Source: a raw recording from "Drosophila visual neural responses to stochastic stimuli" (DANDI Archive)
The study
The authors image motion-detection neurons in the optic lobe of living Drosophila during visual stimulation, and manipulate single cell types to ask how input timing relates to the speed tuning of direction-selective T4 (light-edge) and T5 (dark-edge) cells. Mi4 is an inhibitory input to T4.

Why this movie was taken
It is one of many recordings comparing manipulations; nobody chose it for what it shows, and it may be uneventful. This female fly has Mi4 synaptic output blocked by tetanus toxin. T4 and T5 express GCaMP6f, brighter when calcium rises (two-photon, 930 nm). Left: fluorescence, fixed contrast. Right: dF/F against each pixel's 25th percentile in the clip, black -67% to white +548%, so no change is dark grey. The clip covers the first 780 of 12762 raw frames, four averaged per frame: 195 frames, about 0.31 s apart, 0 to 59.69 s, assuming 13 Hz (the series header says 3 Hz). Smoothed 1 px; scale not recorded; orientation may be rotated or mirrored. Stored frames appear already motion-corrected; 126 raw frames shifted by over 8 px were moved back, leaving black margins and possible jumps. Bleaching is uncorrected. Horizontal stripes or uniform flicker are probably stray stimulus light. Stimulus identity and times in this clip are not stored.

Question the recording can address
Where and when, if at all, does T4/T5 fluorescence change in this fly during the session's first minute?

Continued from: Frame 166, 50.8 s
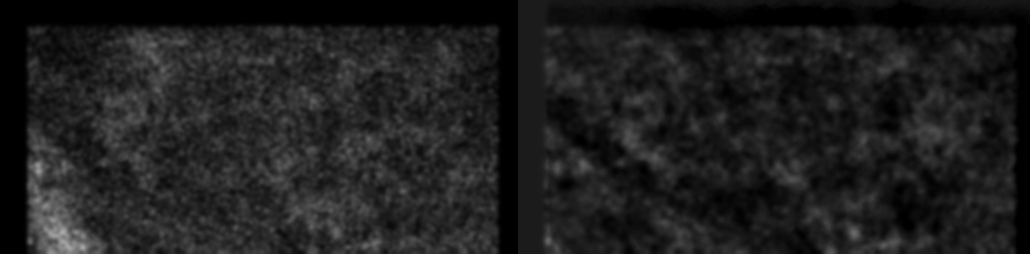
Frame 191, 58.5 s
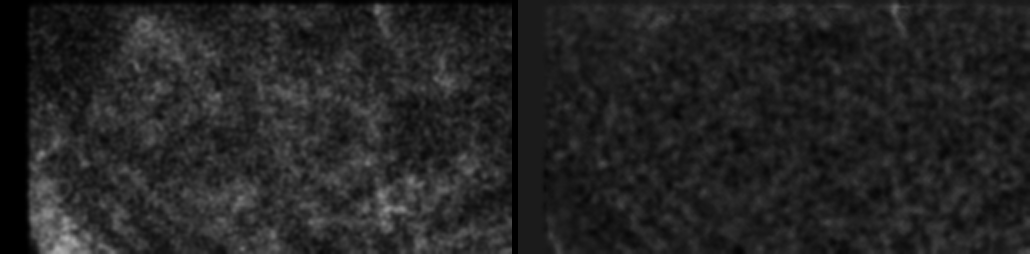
The T4/T5 population stays near resting calcium, with no strong local rise. The mottle of 50.8 s is gone by 52.0 s as the blank margins close, which confirms displacement rather than widespread activity. From 56.6 to 57.2 s margins reopen and a similar mottle returns, with the dark oblique band beside the corner tissue. A few weak foci appear then and are gone by 58.5 s, so they are more likely shifted neurites than a response.

Neither large shift is accompanied by strong activity, so brain movement alone looks less likely to produce, or reliably trigger, the earlier events.

The thin process at the edge of the imaged area at 58.5 s was already visible in fluorescence at 53.2 s, so its faint dF/F could be slight movement. The spacing of the travelling responses, about 10 to 12 s, would place another event near 57 to 59 s, but none is evident yet. Without Mi4 output the cells still rest quietly, though this does not isolate Mi4's role.

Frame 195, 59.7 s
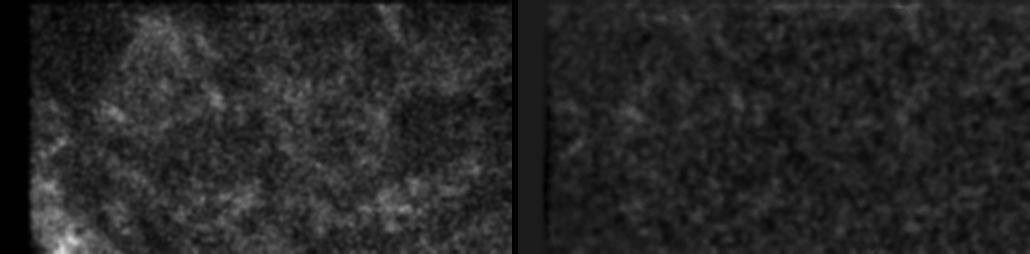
The T4/T5 population ends the minute near resting calcium, with no strong rise in any averaged frame from 58.5 to 59.7 s. Faint oblique bands beside the indicator-rich corner tissue at 59.1 s, and a bright rim along the field edge at 59.4 s, come and go within a frame as the tissue shifts, so they probably reflect movement. At 59.7 s one or two short neurite segments stand out weakly in both panels. They could be the start of a calcium rise or processes entering focus; one frame cannot decide.

The background rises slightly in this last second, and two other flies of this study begin a new response at about 59 s. The next stimulus may therefore just be starting as the clip ends, in cells this field does not yet show. The missing event does not count against a repeating trigger.

Over the minute, the clearest activity is four travelling episodes, near 11 to 14, 24 to 26, 33 to 35 and 46 to 48 s, against a quiet background. The first two run away from the oblique bundle and the last two toward it, at similar speeds. That pattern, and its timing in the other flies, points to moving stimuli. Without stimulus records, separate T4 and T5 signals or an unmanipulated fly, lost Mi4 inhibition cannot be judged.

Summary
T4 and T5 cells compare inputs from neighbouring points in visual space and report light- or dark-edge motion. GCaMP6f tracks their calcium. Tetanus toxin should stop Mi4 from releasing its inhibitory transmitter onto T4.

For most of the minute, the labelled neurites stayed near resting calcium. A compact cluster was bright at 0 to 0.3 s and nearly gone by 1.2 s. Four travelling responses followed. At about 11.1 to 13.8 s and 23.7 to 25.5 s activity began beside the oblique bundle and passed outward through neighbouring neurites. At 33.5 to 35.4 s and 45.8 to 47.7 s it ran the opposite way, from the edge of the imaged area toward the bundle. All four fronts advanced at about 0.3 field widths per second. This probably reflects cells filling with calcium in turn while pumps and exchangers cleared it from earlier ones. After their peaks, strongly active groups lost roughly three quarters of their excess signal per 0.3 s frame. The indicator-rich corner tissue doubled in fluorescence during the first response, so it too was probably active. Broad mottles at 50.8 and 56.6 to 57.2 s were tissue displacement. No strong activity was evident from 58.5 s to the end.

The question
The movie answers where and when. T4/T5 fluorescence rises in small, successive groups of neurites while most neuropil stays near baseline, in four episodes with midpoints about 10 to 12 s apart. The best frames are 11.7 to 13.5 s, 23.7 to 25.5 s, 33.5 to 35.4 s and 46.5 to 47.7 s, with near-rest at 30.5 s between them. Within each episode the activity moved far more than the matched tissue did. Four other flies of the study, one pair also with Mi4 blocked and one pair with other manipulations, responded in the same seconds, and all reversed direction between the second and third episodes. Stimulus-driven motion responses are therefore very likely, although the stimulus itself is not recorded. Saturation hides peak size in the first episode. Separate T4 and T5 signals and any effect of blocking Mi4 cannot be identified, because no unmanipulated fly was compared.

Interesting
1. The path of activity reversed between the second and third responses at nearly unchanged speed. Edges crossing retinotopic columns in opposite directions would do this. In other work each T4 or T5 subtype prefers one of four directions and projects to its own lobula plate layer (PMC5582866), so different subtypes may have been active in overlapping tissue. I am confident in the reversal and moderately confident in its cause. Aligning stimulus records with column receptive fields would test it.

2. The even background rose with the first and third responses and fell with the second and fourth, here and in other flies. If this is stray display light, bright and dark edges alternated, and T4 and T5 may have responded in turn. The corner tissue brightened most clearly in the first and more briefly in the third, which would suit a T4 compartment. Confidence is low to moderate. Labelling T4 and T5 separately, or comparing stimulus polarity, would test it.

3. Large blank margins coincided with strong activity at 11.4 to 11.7 s, yet the tissue stayed within about 2% of the field width, whereas the disturbed frames at 50.8 and 56.6 s brought no strong activity. The early margins may reflect alignment being drawn to bright neurites rather than equally large movement. Confidence is low. Volumetric imaging with a calcium-independent marker, filmed behaviour and unmanipulated flies would separate these.

